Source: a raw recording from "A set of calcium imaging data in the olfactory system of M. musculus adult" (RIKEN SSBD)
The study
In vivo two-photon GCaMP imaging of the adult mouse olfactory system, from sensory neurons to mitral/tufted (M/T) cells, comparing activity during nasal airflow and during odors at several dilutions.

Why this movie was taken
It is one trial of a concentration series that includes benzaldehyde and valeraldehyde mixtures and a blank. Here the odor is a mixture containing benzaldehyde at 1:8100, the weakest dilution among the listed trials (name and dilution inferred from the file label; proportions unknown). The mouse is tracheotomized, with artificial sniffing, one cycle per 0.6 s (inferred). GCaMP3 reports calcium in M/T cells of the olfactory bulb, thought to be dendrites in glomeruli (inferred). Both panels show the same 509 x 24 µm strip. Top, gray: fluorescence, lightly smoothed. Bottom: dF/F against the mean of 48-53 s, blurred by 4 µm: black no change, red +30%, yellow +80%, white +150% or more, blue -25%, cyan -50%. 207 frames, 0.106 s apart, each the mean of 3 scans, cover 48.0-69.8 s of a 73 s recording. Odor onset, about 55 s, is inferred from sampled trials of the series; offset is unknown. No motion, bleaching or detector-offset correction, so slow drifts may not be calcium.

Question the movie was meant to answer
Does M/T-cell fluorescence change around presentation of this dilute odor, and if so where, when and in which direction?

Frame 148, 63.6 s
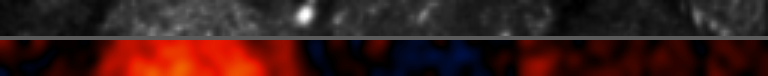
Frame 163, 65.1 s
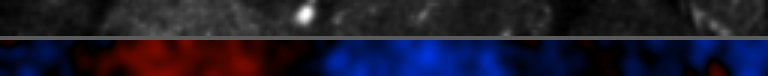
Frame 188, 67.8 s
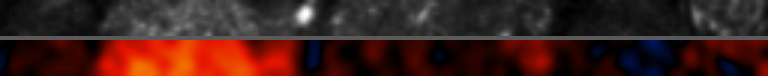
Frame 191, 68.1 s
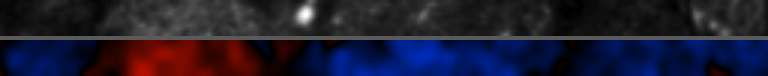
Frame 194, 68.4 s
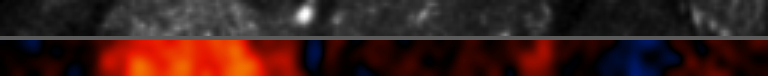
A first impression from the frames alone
The after-response has a different footprint from the odor response: it includes a flank that the odor left near rest. Seen: during the later odor sniffs (about 56.7-61 s) the strong response stops sharply at the glomerulus border and the flank toward the bright body stays near rest. At 62.3 s that flank is already raised about as much as, or more than, the glomerulus. From 62.9 to 68.4 s it pulses with it almost up to the bright body. The hottest zone also moves from the border nearest the bright body, during odor, to the glomerulus interior and far side for much of the after-response. Inference: the after-response may not be a weaker replay of the odor response. Different elements could carry it, such as external tufted or juxtaglomerular dendrites in the shell, or a neighboring small glomerulus released from inhibition. The flank is roughly 20 µm wide, too broad for a submicrometer shift of the bright body alone.

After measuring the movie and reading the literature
After odor ends, a silenced strip reawakens
In one mouse, a strip about 20 µm wide beside a strongly odor-driven glomerulus lit up briefly when the odor arrived, went quiet or below rest while it stayed, and pulsed with the sniffs afterwards, in all three of the four odor trials that had any after-response, so the after-response there is not just a weaker copy of the odor response.

Not tested, because the data do not allow it: odor clearance, what occupies the flank, its sensory input, and whether bulbar inhibition is involved. What follows is a confirmed pattern with an inferred cause.

A glomerulus of mitral/tufted dendrites responds strongly to dilute odor, falls nearly to rest when the odor window ends near 61.5 s, then pulses again with each artificial sniff. The first reader noted that this after-response includes a flank that the odor had spared. After registration and removal of display gamma, the flank core rises at odor onset, sinks almost to rest in later sniffs and returns afterwards: its signal relative to the interior is 0.13, 0.04 and 0.40. The change appears in 3 of 3 odor trials with a positive after-response; in each, all 9 after-period sniffs have a flank share above every late-odor sniff. The fourth odor trial, benzaldehyde mixture 1:100, has no positive after-response and its flank stays below baseline.

At equal interior brightness the flank is below baseline as odor activity decays and above it afterwards (only 2 frames at 1:8100, 12 for valeraldehyde), so bleed or a static indicator nonlinearity fails. Lateral correction barely changes the core in two trials and leaves +8 of +13 in the third. Body width and flank texture show no focus change at 1:8100. The opposite flank of the glomerulus does the reverse. Three-scan averaging blurs time only; the outermost flank is partly body motion.

Several details did not hold. The flank was not simply spared, since it answered odor onset. Its 62.3 s prominence is one sniff, without a lead and not repeated. Most of the map inside the glomerulus is shared between odor and after-response (r 0.86).

My best inference, at about 45%, is a separate small compartment that follows weak stimulus or airflow and is suppressed or adapted by sustained odor, reappearing on residual odor. The blank supports this (flank +42), but that rise is strip-wide with some widening of the bright body. The dose order is imperfect: 1:8100 lies below 1:2700. The after-map is not the blank map. Rebound, peripheral adaptation, a local vessel and slight z-motion remain.

The nearest paper opened describes glomeruli that respond less to stronger odor; another attributes brief post-odor transients to incomplete clearance. What remains new is a spatial detail in one field of one mouse, single trials. A clearance trace, a structural stack and sensory-axon imaging would decide it.

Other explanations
(a) Circuit-made aftereffect (rebound or persistent activity) instead of residual odor: about 25%. For: flank below baseline just before (sniff-mean minimum -12 at 61.9 s). Against: sniff-locked for over 6 s; no rebound in Bz 1:100 after the deepest suppression (-23).
(b) Peripheral adaptation and recovery without bulbar inhibition: about 15%. For: M/T suppression is usually already in the input (PMC8059884). Against: signal goes below baseline at 1:100, though loss of airflow-driven input could do that.
(c) Motion or focus: about 5% for the flank core. Lateral correction leaves +19 of +19 (1:8100), +23 of +24 (1:2700), +8 of +13 (Val). Focus test run: body width after odor equals baseline in 1:8100 (4.01 vs 3.99, frame SD 0.07), slightly up in 1:2700 (4.15 vs 4.03); flank texture correlates 0.96-0.98 with baseline. Small z-motion is not excluded.
(d) Blur or out-of-focus bleed: under 3%; predicts more flank signal in odor.
(e) Static indicator nonlinearity: under 3%; cannot give opposite signs at one interior level.
(f) Hemodynamic shading in odor: about 5%; body brightness did not fall (+2%), but a vessel confined to the flank is not excluded.
(g) Strip-wide suppression: about 2% as sole cause; in 1:8100 adding the mid-strip trace leaves the fit failed (R2 -0.14 to -0.13), though it helped in 1:2700 (0.33 to 0.65) and Val (0.23 to 0.46) with negative weights, which shared suppression would not give. In 1:8100 the mid-strip stays low after odor (-13) while the flank rises.
Could processing make it? Each frame averages 3 scans, which only blurs time (leads under 0.1 s are untestable). The 4 µm blur is in the color panel; the lightly smoothed gray panel shows the effect too. The excerpt ends at 69.8 s, so the end of the after-response is unseen. A fixed strip cannot show whether the flank is part of a glomerulus above or below the plane.

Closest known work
Nearest: PMC11908152 (passages opened): M/T glomeruli with increasing-decreasing or suppressed concentration responses, attributed to intra- and interglomerular inhibition. Same: units that do less with stronger odor. Differs: awake mice, responses during odor, no after-odor footprint in the passages read; and our dose order is not clean enough to classify the flank.
PMC6597857 (opened): small transients right after odor likely reflect incomplete clearance; 9.5% of superficial tufted and 0 of 89 mitral cells respond to clean air. Same: artificial inhalation, residual-odor reading. Differs: no footprint change in the passages read.
PMC8059884 (opened): adapting and suppressive M/T signals, suppression nearly always also in the glutamate input. Differs: no after-odor map in the passages read.
PMC3578271 (opened): juxtaglomerular ON, OFF and inhibited neurons, about 80% of responding cells within 20 µm of the glomerulus border. Differs: cell bodies and offset transients.
PMC4219419 (opened): no off-responses in almost 1000 external tufted cell-odor pairs, occasional in mitral cells; weighs against an external-tufted OFF reading.
PMC6397952 (opened): M/T cells preferring concentration decrements; spikes, not maps.
PMC3610170 (opened): offset responses tied to sniff bursts; sniffing is artificial here.
PMC5890244 (abstract only): sister M/T cells differ in excitation and inhibition.
Left as new: only the spatial detail, that a narrow flank silenced in sustained odor joins the after-response.

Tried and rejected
Phase-correlation registration stopped on a library error; body-centroid registration was used. Rejected: flank lead at 62.3 s; lateral motion as cause of the core flank signal; a single fixed footprint; strip-wide suppression alone; the after-map as the blank map. Narrowed at the final check: 'weakest stimulus drives the flank best' (1:8100 falls below 1:2700; blank rise is strip-wide). Color-map inversion used approximate nodes and includes the unsubtracted offset, so ratios come from gray-panel dF. Body saturation 5-6% of its pixels where printed.

